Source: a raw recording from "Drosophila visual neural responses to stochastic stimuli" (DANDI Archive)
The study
The authors alter ion channel expression in single neuron types of the fly motion-detection circuit, and image living flies viewing visual stimuli, to ask how the timing of excitatory and inhibitory inputs relates to the speed tuning of the direction-selective cells T4 (light edges) and T5 (dark edges).

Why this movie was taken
It is one of many recordings collected to compare manipulated flies with controls. By its label (T4T5_GC6f_Slo), this female is a genetic control carrying the slo overexpression transgene with no target cell type. T4 and T5 express GCaMP6f, brighter when calcium rises; two-photon imaging of the optic lobe, 930 nm excitation. Left: fluorescence, fixed contrast. Right: dF/F against each pixel's 25th percentile in the clip, black -44.3% to white +293.9%, dim pixels damped. The clip covers 0 to 59.69 s, raw frames 1-780 of 12762, four averaged per frame (about 0.31 s), assuming 13 Hz; a series header says 3 Hz, taken as an error. Brief signals are blurred by averaging. Frames appear already motion-corrected, so jumps and black margins can occur; 13 raw frames were moved back. Stripes or uniform flicker are probably stray stimulus light. The stimulus during the clip and the scale are not recorded; the clip may be uneventful.

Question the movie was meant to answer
Where and when, if at all, does T4 and T5 calcium change in this control fly during the session?

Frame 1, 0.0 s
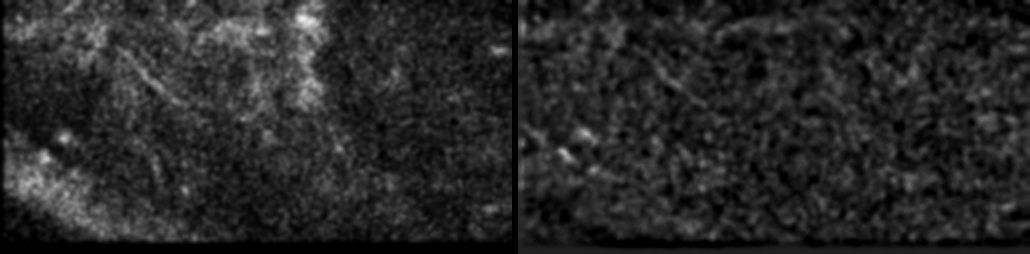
This is the fly's elementary motion detector, imaged in an intact optic lobe. From other work, T4 dendrites in medulla layer 10 and T5 dendrites in the first lobula layer combine excitatory and inhibitory inputs from neighbouring points in visual space. Offsets in position and timing favour one direction of movement, and the axons end in four direction-specific lobula plate layers. The study alters input-cell channels to shift that timing. Slo is a calcium-activated potassium channel that helps repolarise neurons; with no cell type driving the transgene here, T4 and T5 should behave essentially as in an unmanipulated circuit.

GCaMP6f labels patchy neuropil, including a brighter strip, a thin process that is probably a neurite, and a broad band at the tissue's edge. I cannot firmly assign these to medulla, lobula or lobula plate, and resting brightness reflects expression and depth as well as calcium.

T4 and T5 seem to be near rest: dF/F is mostly low, grainy noise, even over the brightest neuropil. A few small spots beside the edge band, and faintly the thin process, exceed their baseline. They could carry local calcium, but a slight tissue shift would also raise sharp structures, so one frame cannot decide.

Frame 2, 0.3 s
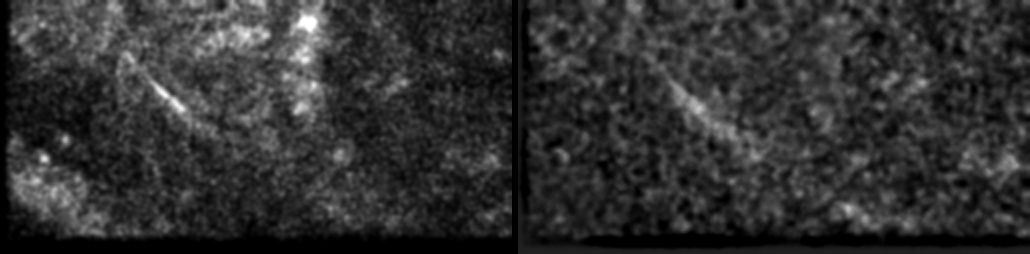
The thin process now stands out more strongly, but this is probably the fly's brain moving slightly through the focal plane, not clear evidence that T4 or T5 fired. Its middle stretch brightens and dF/F rises along much of its length. At the same time a faint hooked branch appears at its upper end, the bright neuropil strip looks more beaded, and the edge band shrinks. Calcium can brighten a neurite, but it would not readily rearrange so many structures at once. The wider black margins also show that the tissue needed realignment, which does not correct movement in depth.

A real calcium rise in the process remains possible, since GCaMP6f can rise within 0.3 s. The spots beside the edge band have lost most of their dF/F elevation, so their earlier signal may also have come from movement. Most of the neuropil still shows only grainy fluctuation, with no coordinated response across the T4/T5 population.

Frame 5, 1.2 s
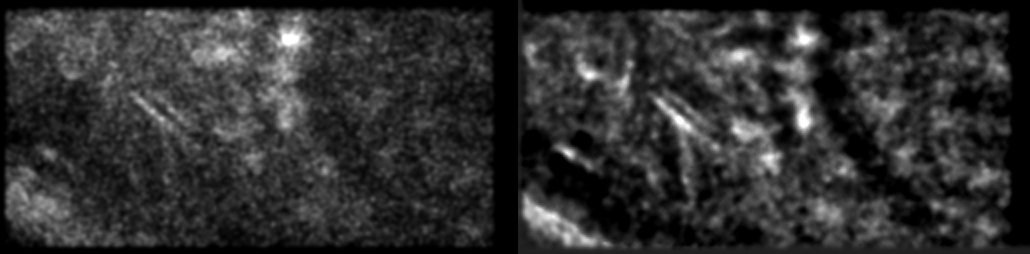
The fly's brain has moved sideways relative to the scan, and T4 and T5 probably did not fire together. At 1.2 s dF/F rises sharply along the neuropil strip, the thin process and the edge band, yet none of them is clearly brighter in raw fluorescence. Dark zones flank the strip and the edge band, as expected when labelled tissue lands on pixels with a dim baseline and leaves bright ones behind. The strip has shifted sideways, and the empty margins have switched sides, so alignment has not held. The fly's own muscle activity may have displaced the brain, but the fly's behaviour is not recorded.

The thin process separates into two parallel lines, which are probably neighbouring T4/T5 fibres. It nearly vanishes at 0.9 s and then returns, but the whole tissue is blurred at 0.9 s, so this reflects movement during averaging and says nothing about activity in the fibres. Small calcium changes could be hidden beneath this motion.

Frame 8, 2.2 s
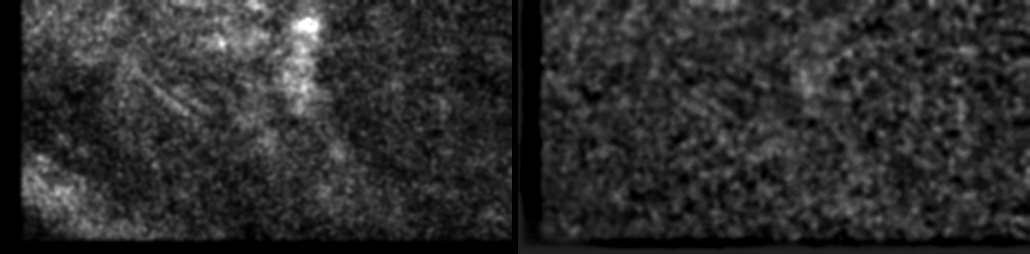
T4 and T5 most likely stayed near their resting calcium level. The apparent activation of the neuropil strip, edge band and thin pair lasts through 1.8 s, then collapses to grainy noise by 2.2 s, just as the tissue jumps back into register. Raw fluorescence of the strip and band barely falls, and the dark flanks vanish with the bright areas. GCaMP6f decay would dim the neurites themselves and would not reset every structure at once, so a sideways alignment error explains nearly all of this signal.

One line of the pair brightens at 1.5 s and fades by 1.8 s, which could be a brief calcium change or a small focal shift. Both lines are visible at 2.2 s with no clear dF/F rise, so the pair is part of the resting anatomy, probably T4/T5 fibres. The lower strip keeps a faint elevation, too weak to call a T4 or T5 response.

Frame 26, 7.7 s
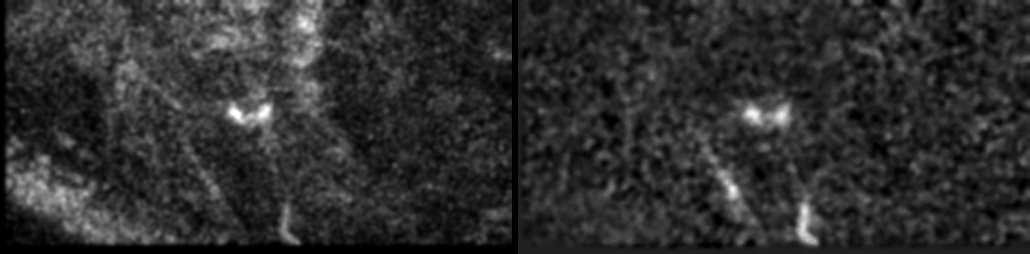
After a quiet stretch, a few T4/T5 processes and arbors probably show a local calcium rise. From 2.2 to 6.8 s the neuropil strip and edge band keep roughly their resting brightness, and dF/F is mostly grainy. One line of the thin pair brightens modestly at 3.1 s, then fades in and out, as small focal shifts would produce.

By 7.7 s a two-lobed element just beside the strip's lower end is about twice its resting brightness. Two fine processes, one ending in a hook, appear with it in both raw fluorescence and dF/F. The strip and the spots by the edge band stay in register and keep their resting pattern, and no dark flanks appear, so sideways misalignment explains this poorly. Calcium rising together in arbors and in the fibres that may serve them fits better, although a focal shift is not excluded. The strip and band show no matching rise. Another control fly recorded in the same series also brightens from about 8 s, which suggests a visual stimulus, although none is recorded.

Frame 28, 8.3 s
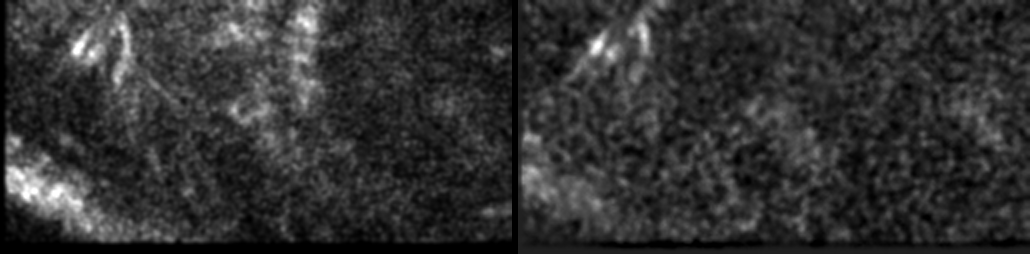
Calcium probably spreads to another set of T4/T5 fibres and to the edge band. The two-lobed element decays in place, from about 2.1 times rest at 7.7 s to 1.7 at 8.0 s and 1.4 at 8.3 s, as GCaMP6f would as calcium falls. Meanwhile a forked set of processes lights up on the other side of the neuropil, nearer the edge band. By 8.3 s the hook is almost gone and the fork has gained a second bright limb at about twice its resting level. These limbs lie within a fan of fibres that is faintly visible at rest, so existing neurites brightening is more likely than new branches entering focus.

The edge band rises diffusely to about 1.5 times rest while the neuropil strip stays flat. In other work T4 and T5 cell bodies lie in the lobula plate cortex and send an axon inward (PMC4496578). Band and fork could therefore be cell bodies and their fibres, but that is a guess; the band could also hold dendrites. A small focal contribution cannot be excluded.

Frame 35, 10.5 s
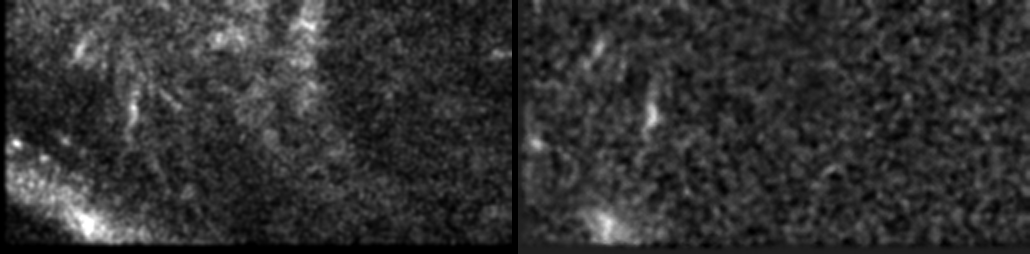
The response in the T4/T5 fibres and edge band continues, and its position shifts along both. The band's rise is strongest at one end at 8.6 s, about 1.7 times rest. From 9.2 s a stretch farther along takes over and stays near 1.8 times rest through 10.5 s. It has no dark flank, so a sideways alignment error fits poorly. One fork limb fades by 8.6 s, the other holds at about twice rest until 9.5 s, and a thin process below the fork brightens from 9.2 s and is sharp from 9.5 to 10.5 s.

This handover could mean that neighbouring neurons are recruited in turn, as a stimulus crossing adjacent receptive fields would do, but the stimulus is unknown. An oblique fibre crossing the imaging plane could also hand brightness along. The strip and the spots by the edge band keep their resting pattern throughout, which favours calcium. The strip shows no dF/F rise, so T4 and T5 still show no population-wide response.

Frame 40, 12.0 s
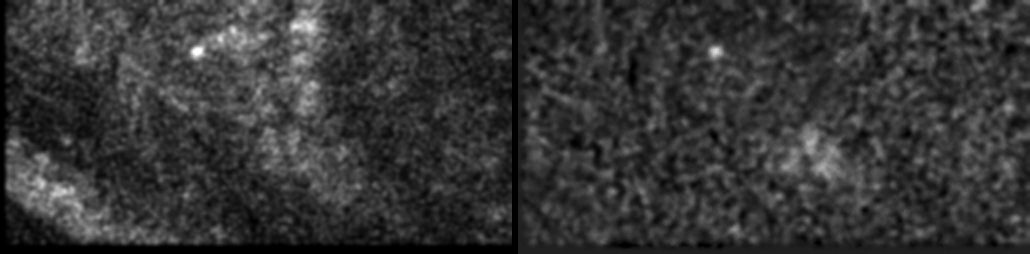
The response in the fibres and edge band ends, and two other small groups of T4/T5 arbors then brighten. The band patch falls from about 1.8 times rest at 10.5 s to 1.4 at 10.8 s and is near baseline by 11.1 s. The process below the fork falls over the same two steps, as calcium in connected or co-driven neurons would. As they fade, a faint patch appears across the strip at 10.8 to 11.1 s. By 11.4 s dF/F is grainy noise everywhere.

The neuropil beyond the lower end of the strip then brightens diffusely at 12.0 s, to about 1.4 times rest, in raw fluorescence and dF/F with no dark flank. The strip does not rise. A local calcium response is the better reading, partly because another control fly in this series also responds in a compact group at 12 s; a focal change could contribute. A compact spot beside the strip, first seen at 11.7 s, brightens further, and could be an active varicosity or a small structure moving slightly through focus.

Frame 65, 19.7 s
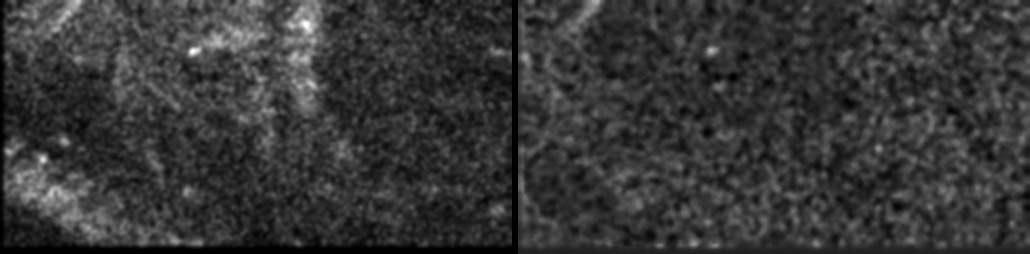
T4 and T5 stay near rest through most of this interval. From 13.2 to 18.5 s the neuropil strip and edge band hold steady, and dF/F is grainy noise. This is the longest quiet stretch so far. Another control fly in this series is silent over the same seconds, so the stimulus was probably absent or ineffective then, but no stimulus record confirms it.

The diffuse patch beyond the strip drops to a faint trace by 12.3 s and is gone by 13.2 s, a decay that GCaMP6f could show after a brief response; a focal change could also remove it.

The compact spot beside the strip fades by 13.2 s, returns by 15.1 s and then comes and goes repeatedly. An active varicosity could do this, but so could a small structure bobbing through focus. At 19.7 s a sharp oblique process appears above the edge band with raised dF/F, while the strip and band do not rise. It is probably one fibre of the tract, either briefly active or carried into focus.

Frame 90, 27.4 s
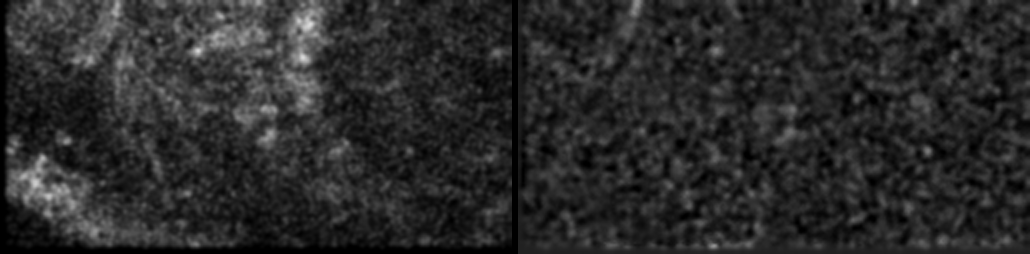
Calcium probably sweeps through neighbouring T4/T5 arbors along a path beside the neuropil strip. After little activity up to 23.1 s, a short streak brightens in the distant tissue beyond the strip at 23.4 s and sharpens at 23.7 s. The signal then lies nearer the strip at 24.0 s, fills a three-lobed cluster by its lower end at 24.3 s, and reaches the elongated patch beside its upper part by 24.9 s. The old sites fade as the new ones rise, all within about 1.5 s, and the strip itself stays flat. A moving edge crossing adjacent receptive fields could impose this order, but the stimulus is not recorded. Another control fly in this series also responds between 23.4 and 24.6 s.

The patch stays about 1.5 to 1.7 times rest through 26.2 s, while the cluster brightens again, peaking near 26.2 s. The oblique process returns from 24.6 s and is strongest near 26.8 s, so this later phase may include calcium in that fibre or a small focal shift. Patch and cluster are near rest by 27.4 s.

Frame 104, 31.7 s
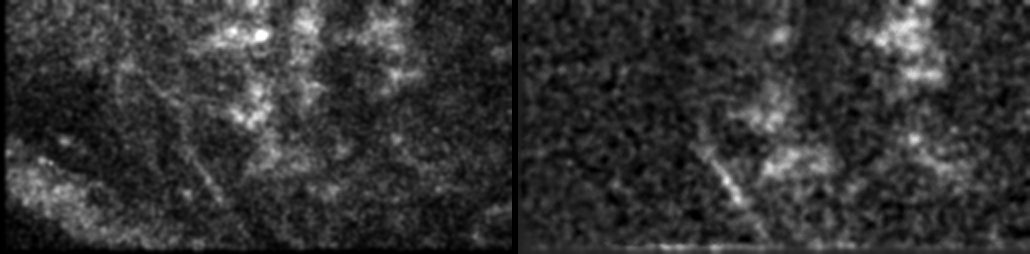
T4 and T5 show the most widespread calcium rise so far, probably a second sweep through their arbors. After the earlier patches settle by 28.0 s, a compact spot in the distant tissue brightens in place from 28.9 to 29.8 s and is gone by 30.2 s. Only faint, diffuse brightening follows until 31.1 s.

At 31.4 s neuropil on both sides of the strip lights up, mainly beyond its lower end, including the site of the compact spot. By 31.7 s the signal has moved toward the upper part of both regions: the lobed cluster is about 1.8 times rest, the end of the elongated patch is bright, and a broad column across the strip is brightest near its top. The cluster lights up where it did at 24.3 and 26.2 s, which favours recurrent activity in the same arbors. The strip between them stays flat; it might hold cells tuned to another direction, but that is a guess.

A sharp straight process also appears at 31.7 s. It could be an active fibre, although a focal shift is not excluded.

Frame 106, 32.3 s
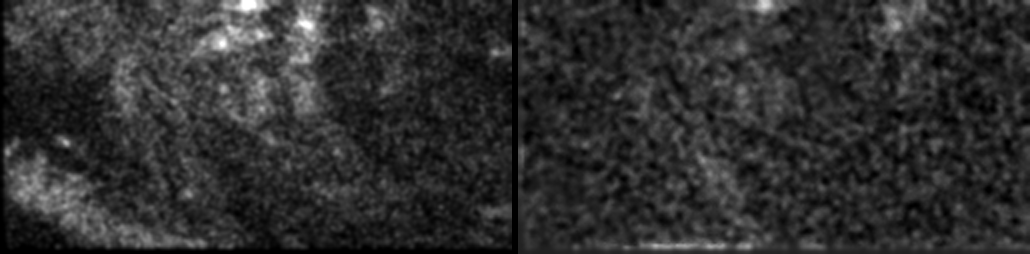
The calcium sweep leaves T4 and T5 toward the upper limit of the imaged tissue, and most arbors return close to rest within about 0.6 s. At 32.0 s the neuropil below the lobed cluster has dropped into noise, while the cluster, now broader and ring-like, is still about 1.7 times rest. The upper end of the elongated patch and the top of the column across the strip are also bright. By 32.3 s the cluster is nearly at baseline, and only the column's upper end and a spot above the elongated patch remain raised.

Sites nearest the start of the sweep therefore fade first and those at the far end last, as GCaMP6f decay after recruitment in turn would leave them. The strip and the spots by the edge band keep their resting pattern. The straight process broadens into a faint smear, which could mean neighbouring fibres brightening weakly or a small defocus, so a minor focal contribution remains possible. The strip stays flat.

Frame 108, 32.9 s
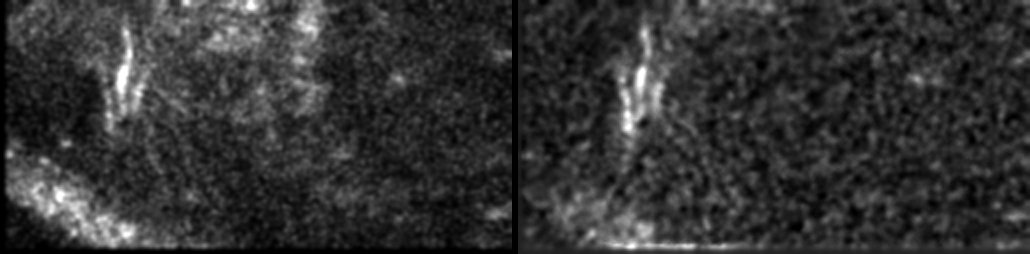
Calcium probably rises in the forked T4/T5 fibres and the edge band, as it did near 8.3 s, while the arbors that were active at 31.7 s fall silent. A faint oval patch with brighter sides appears between the strip and the edge band at 32.6 s. By 32.9 s it has become a sharp set of parallel limbs, bright in both raw fluorescence and dF/F. They overlie fibres faintly visible at rest, so existing neurites becoming brighter is the simplest reading; a blur that sharpens could also include a small focal shift.

The edge band rises diffusely to about 1.6 times rest alongside the fork, the same pairing seen at 8.3 s. Fibres and band may belong to the same neurons, though that is a guess. The strip stays flat and in register. The column's upper end fades by 32.6 s and the spot above the elongated patch by 32.9 s. Another control fly in this series shows fibres and edge band brightening together at the same time, which a chance brain movement would not explain.

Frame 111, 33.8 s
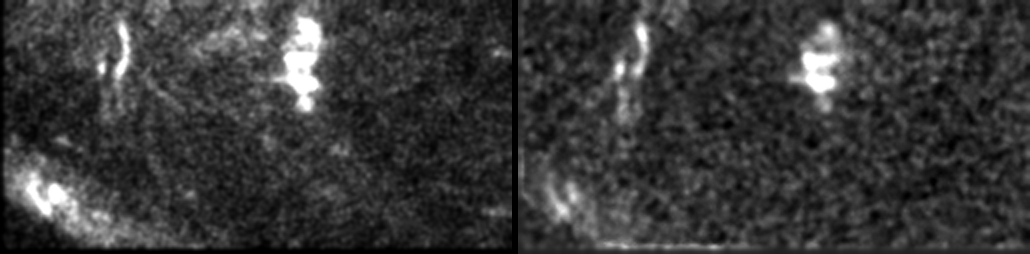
A compact group of T4/T5 arbors in the neuropil strip now gives the clearest calcium response so far. The strip, flat through the earlier episodes, lights up at its upper part at 33.5 s. By 33.8 s a chain of rounded lobes with a short side branch is about 1.6 to 1.8 times its resting brightness, in both raw fluorescence and dF/F. The signal rises over strip tissue already visible at rest, with no dark flank, and within GCaMP6f's rise time. The swellings resemble varicosities of one or a few neurons. The later brightening of the lower lobes suggests neighbouring cells recruited in turn, perhaps by a moving stimulus, but that is a guess.

The fork stays at about twice rest and loses limbs gradually. The edge band's diffuse rise moves along the band and narrows to a small looped patch at 33.8 s, perhaps a few active cell bodies or dendrites. The strip responds only after the earlier rise in the neuropil on either side of it has ended, as a layer with another preferred direction could, though this too is a guess.

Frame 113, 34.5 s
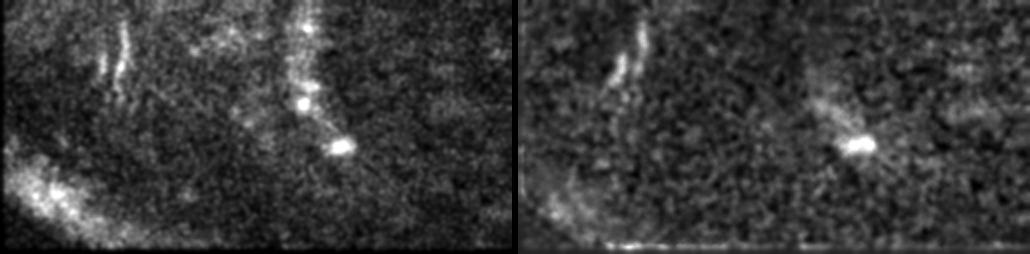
A calcium response now travels through neighbouring T4/T5 arbors, the strongest case for genuine activity so far. At 34.2 s the upper lobes have dropped to about 1.2 times rest while the lowest two are brilliant, about twice rest. By 34.5 s those have fallen to about 1.5 times rest, and a compact site beyond the strip's lower end lights up, joined to it by a faint oblique trail. The strip stays in place as its signal passes, and the new site was already faintly visible at rest, so existing arbors brightening fits well. Because these neuropils map visual space, a moving edge crossing adjacent receptive fields could produce this order, but that is a guess without the stimulus.

The lobes lose roughly half of their extra brightness per averaged frame, which GCaMP6f decay allows, so an oblique object sliding through focus is not needed. The edge band's looped patch fades and the fork thins over the same time, so the fibre and band response is also declining.

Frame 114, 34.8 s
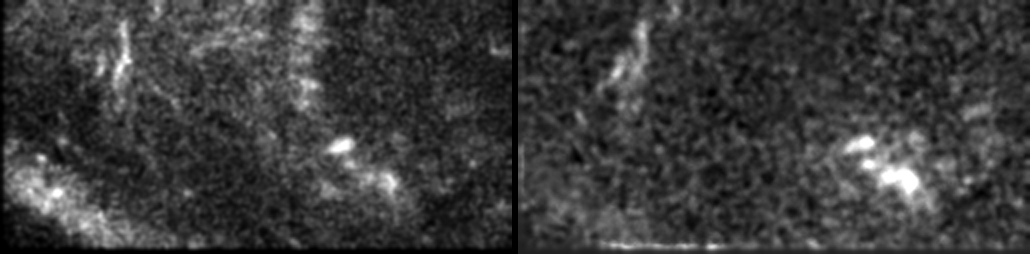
The calcium signal keeps advancing away from the neuropil strip, as expected if neighbouring T4/T5 arbors are recruited in turn. By 34.8 s the oblique trail from the strip has faded to noise, the compact site has shrunk but stays bright in place, and a small spot and a larger lobed cluster have lit up beyond it, in both raw fluorescence and dF/F. The overlap between old and new sites fits GCaMP6f decaying in one arbor while the next rises. A moving edge crossing adjacent receptive fields could impose this order, but that is a guess.

The new cluster lies where little was visible at rest. Arbors with dim resting GCaMP6f can become visible only when calcium rises, and the resting strip and edge-band spots have not changed their pattern, so a branched object crossing the focal plane is a weaker explanation. The fork is still well above rest. The strip itself is back near rest, with no population-wide response.

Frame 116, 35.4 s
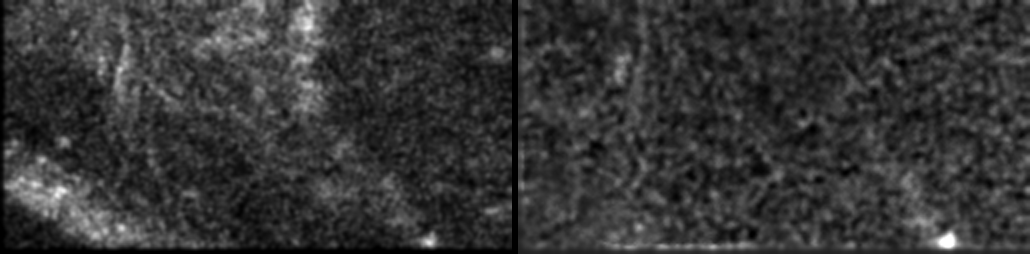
A calcium wave through neighbouring T4/T5 arbors is now the best explanation, because the signal keeps its direction and leaves a graded trail. At 35.1 s the compact site beyond the strip falls to a faint remnant, while the lobed cluster gives way to an elongated, angled group farther along, with a weak diffuse rise beside it. By 35.4 s that group is almost at baseline and one small site at the limit of the imaged tissue is brilliant. The faint residue lies mainly just behind this site, where activity was most recent, as GCaMP6f decay would leave it.

Since 33.5 s the signal has thus passed from the upper strip to the limit of view in about 2 s, opposite to the sweep that ran beside the strip between 23.4 and 24.9 s. In other work, T4 and T5 axons in each lobula plate layer share one preferred direction, for example upward in layer 3 and downward in layer 4 (PMC5582866). Neighbouring layers could carry these opposite sweeps, but I cannot assign the layers here. The fork fades as well. The strip keeps its resting brightness.

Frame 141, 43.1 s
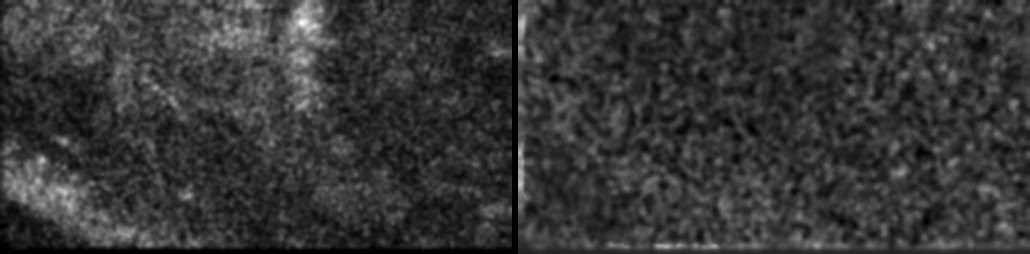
T4 and T5 return to rest after the travelling signal and show no comparable response through 43.1 s. The brilliant site at the limit of the imaged tissue fades in place over 35.7 to 36.3 s, roughly halving in each of the first steps, as GCaMP6f decay would do. Its faint trail has already gone. After that dF/F is mostly grainy noise, while the neuropil strip and edge band keep their resting brightness. A brighter knot in the upper strip at 39.4 to 41.8 s has no clear dF/F rise, so it is probably not activity. One fibre where the fork had been rises faintly at about 41 to 42 s, too weakly to call a response.

The travelling signal, the fork and the edge-band rise end within about a second of each other, as they would if one bout of stimulation drove them all. Another control fly in this series is silent over the same period. Without the stimulus record, the silence could mean a blank screen or an ineffective stimulus.

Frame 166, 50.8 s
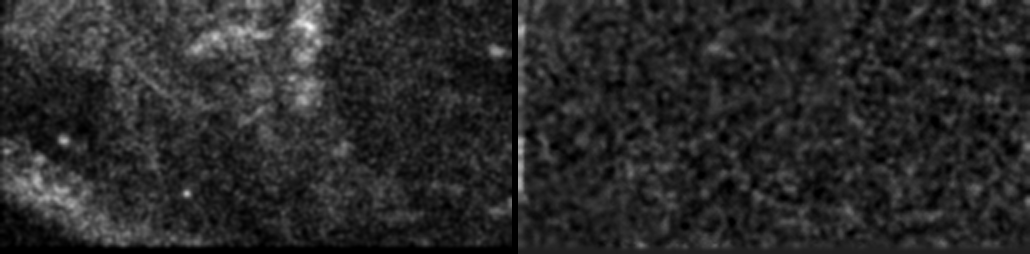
A second calcium sweep passes through the neuropil strip and on into the T4/T5 arbors beyond it. T4 and T5 stay near rest through 45.5 s. At 45.8 s the upper strip brightens in place to about 1.5 times rest, and at 46.2 s its lower lobes take over, with weaker patches across the strip. By 46.8 s the strip is back near rest and a chain of lobes runs obliquely from its lower end; at 47.1 s the brightest point is farther along, and another group lights up near the limit of the tissue. At 47.4 s only a fading trace is left.

This is the same path and direction as at 33.5 to 35.4 s, again in under 2 s. The edge band holds its place and the fork does not appear, so brain movement is a weak explanation. A moving edge recruiting neighbouring receptive fields fits well, but the stimulus is not recorded.

By 50.8 s T4 and T5 are again near rest. The neuropil beside the strip and two compact spots near the edge band look sharper with little or no dF/F rise, probably a small focal change.

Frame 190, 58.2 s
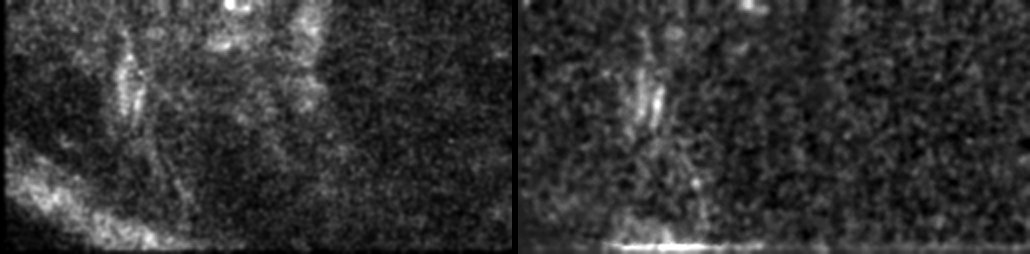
Calcium responses return in T4/T5 arbors and then in the fibres and edge band, in the same order as at 29 to 33 s. A compact crescent in dim neuropil well beyond the strip brightens from 53.8 to 55.4 s, where the spot at 29 s had been. At 55.7 s broad groups light up beside it and below the strip's lower end. At 56.0 to 56.3 s the signal reaches the upper column across the strip and a ring-like cluster beside the strip, about twice rest, while fine processes appear below, one of them hooked. These fade by 56.9 s.

From 57.5 s parallel fork fibres and the edge band brighten, and a process below the fork is about twice rest at 58.2 s. The neuropil strip stays flat. So specific a repeat fits the same stimulus sequence better than a chance brain movement, although the stimulus is not recorded. The brain has drifted slightly since about 53 s, since the thin pair no longer matches its resting pattern well, so a small focal contribution is possible. The edge band's bright lower rim lies at the image margin and is probably an alignment artefact.

